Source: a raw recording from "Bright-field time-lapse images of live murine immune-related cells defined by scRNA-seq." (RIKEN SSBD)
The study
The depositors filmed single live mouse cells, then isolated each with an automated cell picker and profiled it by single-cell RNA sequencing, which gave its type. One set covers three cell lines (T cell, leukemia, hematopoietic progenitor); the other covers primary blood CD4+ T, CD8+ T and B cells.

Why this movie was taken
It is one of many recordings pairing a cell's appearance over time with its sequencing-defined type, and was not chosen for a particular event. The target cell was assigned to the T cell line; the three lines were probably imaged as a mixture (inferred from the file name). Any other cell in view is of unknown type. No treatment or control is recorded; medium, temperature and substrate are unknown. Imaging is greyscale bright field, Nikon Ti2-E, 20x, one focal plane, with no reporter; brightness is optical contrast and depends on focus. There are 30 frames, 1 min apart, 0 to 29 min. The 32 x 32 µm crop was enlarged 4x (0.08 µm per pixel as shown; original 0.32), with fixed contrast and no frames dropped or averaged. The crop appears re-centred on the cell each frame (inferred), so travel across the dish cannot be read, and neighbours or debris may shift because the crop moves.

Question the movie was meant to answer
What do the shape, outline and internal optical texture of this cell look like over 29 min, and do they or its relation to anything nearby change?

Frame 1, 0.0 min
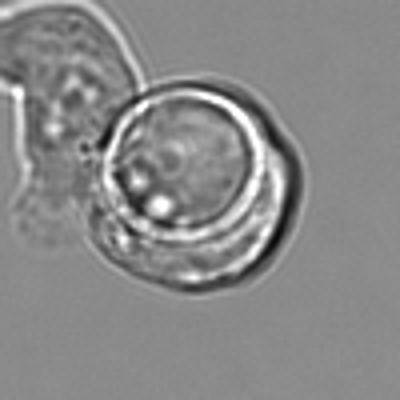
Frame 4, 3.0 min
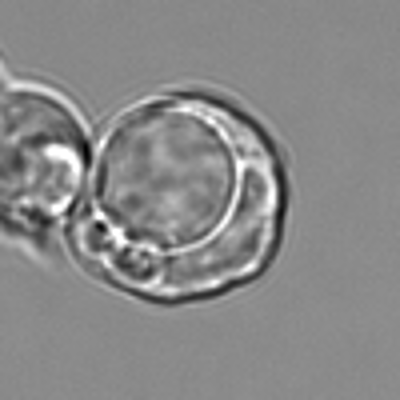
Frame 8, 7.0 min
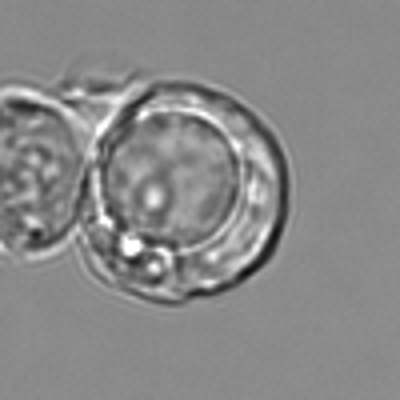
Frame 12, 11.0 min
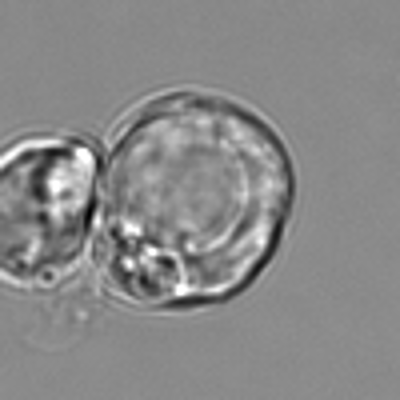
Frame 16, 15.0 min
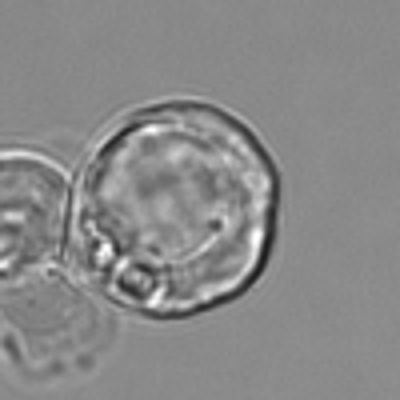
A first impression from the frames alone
Possible cell-in-cell arrangement: the inner body matches the free neighbour in size and sits beside a smooth, sharply outlined pocket in the crescent. Frames: the inner body is about 11 µm wide, like the rounded neighbour (about 11 µm), inside a unit about 17 µm across. It has a continuous round edge where focus allows. From 1 to 5 min the crescent holds a smooth, sharply outlined elongated pocket on the side away from the vesicles. Knowledge: hosts in entosis often have a crescent-shaped nucleus pushed aside by the inner cell. Inference: the pocket could be a host nucleus and the body an enclosed cell. Against this, the body lacks the refractile vesicles seen in the neighbour, and its edge contrast suggests lower optical density than the surrounding cytoplasm, which suits a nucleus or a vacuole. The answer matters for the dataset, because picking one 'cell' could have captured two transcriptomes. This remains one of three readings.

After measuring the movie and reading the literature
Large round compartment in a T-line cell, unidentified
One cell assigned to a mouse T cell line holds an 11 µm round compartment off to one side; its optics suggest something much less dense than the surrounding cytoplasm, perhaps a fluid-filled vacuole, but without a DNA or membrane stain a nucleus or a swallowed cell cannot be ruled out.

What would decide the matter, a DNA or membrane stain, a z-stack or this cell's expression profile, is not available, so the compartment's identity stays open. This is one cell.

The anatomy is as the first reader described. An off-centre round body 10.8-11.3 µm wide lies in a unit of about 17 µm. The rounded neighbour measures 10.6-11.5 µm, median 10.9, so the size match holds. A smooth, thin-edged region follows the crescent in frames 2-6 (by eye). None of five other movies shows this arrangement.

Size alone does not make the body a cell. Its edge is bright outside and dark inside while the cell's rim, in the same frames, is the reverse, as expected of something less dense than the crescent. Body-edge contrast rivals that of the rim, median ratio 0.84 over 14 frames. I fitted edge profiles in those frames to simulated defocused spheres. A core as dilute as medium fitted best in 8 of 14, one of them a tie. A core 0.012 less refractive than cytoplasm won 3, an inner cell with a 0.15 µm fluid gap won 3, and a core 0.003-0.005 below, like an ordinary nucleus, won none. Published HeLa nuclei are about 0.002 below cytoplasm.

So a low-density body is favoured in 11 of 14 frames, but a vacuole over a very dilute nucleus only by margins of 0.01-0.05 in explained variance. Against the vacuole, frames 5-9 have ratios of 0.51-0.67, below its curve at the fitted focus, and the body's centre is never smooth: SD at least 8.9 against about 1.3 in background. Cytoplasm above or below could supply that texture. I put a vacuole with the nucleus pressed into the crescent at 50%, a low-density nucleus at 27%, an enclosed cell at 20%.

Could processing create it? Enlargement and the fixed contrast stretch cannot create an 11 µm circle that persists for many frames while the neighbour moves. But a single plane, defocus and late saturation do set edge brightness and polarity, so density is inferred from a model with ideal spheres and assumed indices. A gap below the 0.32 µm original pixel cannot be seen directly. Late arcs in the disc probably are the overlapping neighbour's rim.

The record is silent and no paper was found. Entosis gives the same outline; the nearest match to my reading is the giant unilocular vacuole of suspended mammary epithelial cells. What remains new is at most an unstained lymphoid-line example. The practical advice is modest: check this cell's profile for a doublet.

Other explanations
Eccentric nucleus of unusually low density (swollen or injured cell), 27%. For: 3 of 14 frames fit a core 0.012 below cytoplasm best; size plausible for a large lymphoblast; mottling could be chromatin. Against: HeLa nucleoplasm is only about 0.002 below cytoplasm (1.3522 v 1.3545), and cores 0.003-0.005 below won 0 of 14; but if the real defocus were 4-5 µm, cores 0.003-0.008 below could reproduce the ratios in frames 5-9. The crescent pocket stays unexplained. || Enclosed cell, 20%. For: same size as the neighbour (10.9 µm), crescent pocket, persistent texture, 3 of 14 frames (6, 7, 9) best fitted by an inner cell with a 0.15 µm gap and one tied (20). Against: best in none of the other 10; no separate nucleus or vesicle set was seen inside. Absence of a double contour is weak evidence, since a 0.15 µm gap is below the 0.32 µm original pixel. A degraded, low-density inner cell would mimic a vacuole. || Two cells overlapping at different heights, 3%. Arcs in late frames probably are the neighbour's rim, but the body is present in frame 1 with the neighbour outside.

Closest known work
Nearest, PMC11542918 (passages opened): suspended mammary epithelial cells form one giant unilocular vacuole, noticed while studying entosis and distinguished from it by holding no cell. Same: one vacuole filling most of a rounded cell. Differs: epithelial, mainly after actin inhibition, and not seen in the tested cell types from other tissues. PMC5624876 (opened): entosis in A431 and MCF7; a first-stage inner cell is round, full-sized and close against the vacuole, with a crescent host nucleus; same outline, but stained and shown by EM. PMC7563411 (opened): crescent nucleus and entotic vacuole as criteria. PMC4329815 (opened): methuosis, usually many phase-lucent vacuoles; no lymphoid case in the passages read. PMC8816383 (opened): HeLa nucleoplasm less refractive than cytoplasm. PMC10907354 (not opened): entosis review. Left as new: at most one unstained lymphoid-line example, identity unsettled.

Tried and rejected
Texture persistence: body consecutive-frame correlation median 0.41 v 0.26 for frames at least 4 min apart; undecided, as 1 of 3 control cells failed the test (plate8_65, 0.31 v 0.36 at lag 10) and two passed (0.62 v 0.33; 0.54 v 0.35). Whole-disc texture SD 13-23 v 23-29 in other cells: confounded by focus. My earlier remark that frames 28-30 are almost featureless is withdrawn: central SD there is 9.8-13.2, no lower than in frames 9 and 17 (9.4, 8.9). Dark dots over the lower body in frames 18-21 change place each minute, but may lie above or below it. Ratios from frame 22 on dropped: defocused, up to 2.3% of pixels saturated. Whole-mask sizing merged the neighbour. Ratio alone loses power at about 4 µm defocus or more, earlier than the 6 µm I first stated; hence the joint fit.

